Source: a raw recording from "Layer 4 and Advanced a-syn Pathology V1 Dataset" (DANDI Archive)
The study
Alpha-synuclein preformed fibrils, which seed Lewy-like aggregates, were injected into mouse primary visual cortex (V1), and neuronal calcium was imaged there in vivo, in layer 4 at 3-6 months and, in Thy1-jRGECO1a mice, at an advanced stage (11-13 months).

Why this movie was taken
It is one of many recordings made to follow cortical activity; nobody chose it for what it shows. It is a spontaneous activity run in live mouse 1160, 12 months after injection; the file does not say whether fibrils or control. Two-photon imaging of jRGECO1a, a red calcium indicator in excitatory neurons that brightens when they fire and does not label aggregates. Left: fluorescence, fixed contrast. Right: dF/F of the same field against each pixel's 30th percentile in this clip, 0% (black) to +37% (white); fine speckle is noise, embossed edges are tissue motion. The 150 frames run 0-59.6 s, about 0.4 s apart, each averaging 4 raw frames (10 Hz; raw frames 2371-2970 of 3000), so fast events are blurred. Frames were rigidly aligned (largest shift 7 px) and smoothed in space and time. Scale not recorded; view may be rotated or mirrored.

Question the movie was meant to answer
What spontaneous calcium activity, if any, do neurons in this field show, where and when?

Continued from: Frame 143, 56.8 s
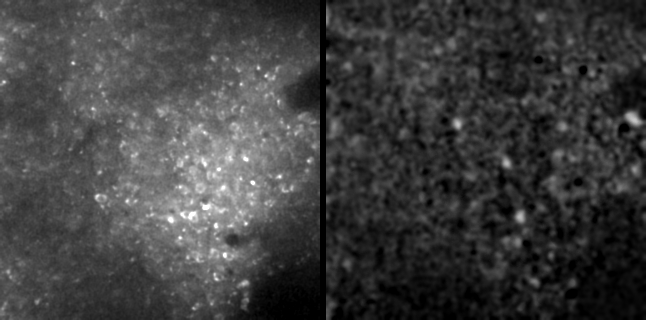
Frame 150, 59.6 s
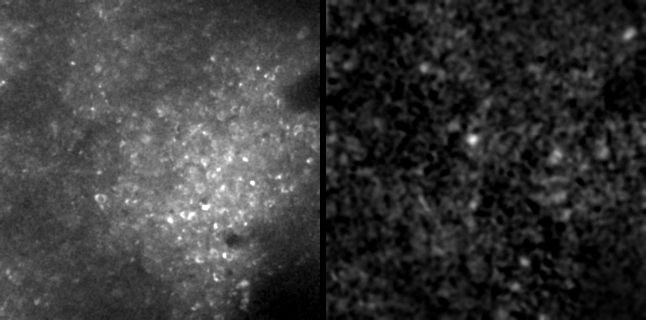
The network's diffuse rise peaks at 57.2 s and then subsides over about 1.6 s, with firing passing through separate neurons until the clip ends. At 57.2 s one central neuron leads, close to the top of the scale, while another nearer the small round vessel is almost as strong. By 57.6 s a third, rising since 56.8 s, matches the first. All are weak or gone by 58.4 s, so their bursts were probably brief.

By 58.0 s a neuron in the corner beyond the upper vessel is active; it is strongest at 58.4 s, visible in fluorescence, and then dims slowly through 59.6 s. That is far slower than indicator decay, so it probably continued spiking while the neuropil sank to a low level at 58.8-59.2 s, though well above the silence at 55 s. A weak glow persists between the large vessels, from local synaptic drive or a slight tilt.

The signal beside the upper vessel peaks again at 58.4 s and fades by 59.2 s, now without its dark partner, so firing probably contributes.

Another central neuron starts at 59.2 s and leads at 59.6 s as neuropil weakly returns. The clip thus ends as it ran: sparse, asynchronous firing over a fluctuating background.

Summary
Excitatory neurons in this V1 field fire sparsely, mostly as brief bursts. Spikes admit calcium, jRGECO1a brightens, and pumps and buffers clear the calcium, usually within about a second. The active set kept changing, but some cells returned: a ring-shaped cell at the upper vessel's edge (about 2, 23 and 37 s), a central neuron discharging strongly at 7.6-8.8, 21.6-22.4 and 44.8-45.2 s, and above all its close neighbour, which burst at least eight times, four of them between 42 and 49 s.

Behind these bursts, neuropil signal rose and fell every few seconds, probably following shared synaptic input. The widest rise in steady tissue, at 14.0 s, was back to its earlier level by 14.8 s. The brain moved at 20.4-21.6 s, a central cluster fired as it settled, and a deep quiet followed at 23.6-25.2 s. A local group activated together at 42.8 s. Rises at 45.6 and 52-54 s were mixed with tissue shifts; the silence at 55.2-55.6 s and the rise at 57.2 s were not. The clip ended with another single neuron active against weakly returning neuropil.

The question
The movie answers the question in good part. Neurons here are spontaneously active, mainly as sparse, asynchronous bursts scattered across the field, most often seen between and around the vessels where labelled cells are clearest. The best evidence is isolated somata far above their surroundings in still tissue: 12.4 s (near the small round vessel), 36.8-37.2 s (the vessel-edge cell, its ring visibly brighter) and 38.0-38.4 s (a distant cell rising from a silent field).

The population silences are also probably real. In the deepest ones the diffuse glow fell by 8-14%, yet steadily bright bodies kept their contrast and sharpness, which absorption by blood or defocus would have reduced. Another spontaneous run from this mouse shows similar lulls. Of the rises, the one at 52-54 s is the least certain. Spike counts, firing rates, cell-to-cell coupling and any effect of alpha-synuclein cannot be determined.

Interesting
1. One of the central pair burst about every two seconds from 42 to 49 s, barely returning to baseline between bursts, after firing at about 9, 15, 22 and 28 s. It could belong to a highly active minority or receive rhythmic input; being next to a strongly firing cell does not show coupling. Recurrence is fairly certain; special status is not. Rank event rates across full, motion-corrected sessions and compare treatments.

2. A few neurons began firing while neuropil sat at its floor (10.8, 38.0 and 42.0 s), so private input or high excitability can trigger a burst without shared drive. Other apparent cases, such as 23.2 and 37.2 s, were bursts begun during raised neuropil that outlasted it. I am moderately confident, since only three onsets support this. Test with neuropil-corrected traces at full frame rate and targeted patch recording.

3. Deep silences recurred (1.2, 10.8, 24-25, 37.6-38, 41.6 and 55-56 s), most with no movement just before, so movement is not needed for them. They may be withdrawals of synaptic drive, and show that the usual baseline glow includes ongoing activity. Confidence is moderate: diffuse signal from other depths could contribute. Record local field potential, running and pupil with a calcium-insensitive fluorophore; a dip shared by both fluorophores would indicate an optical cause.

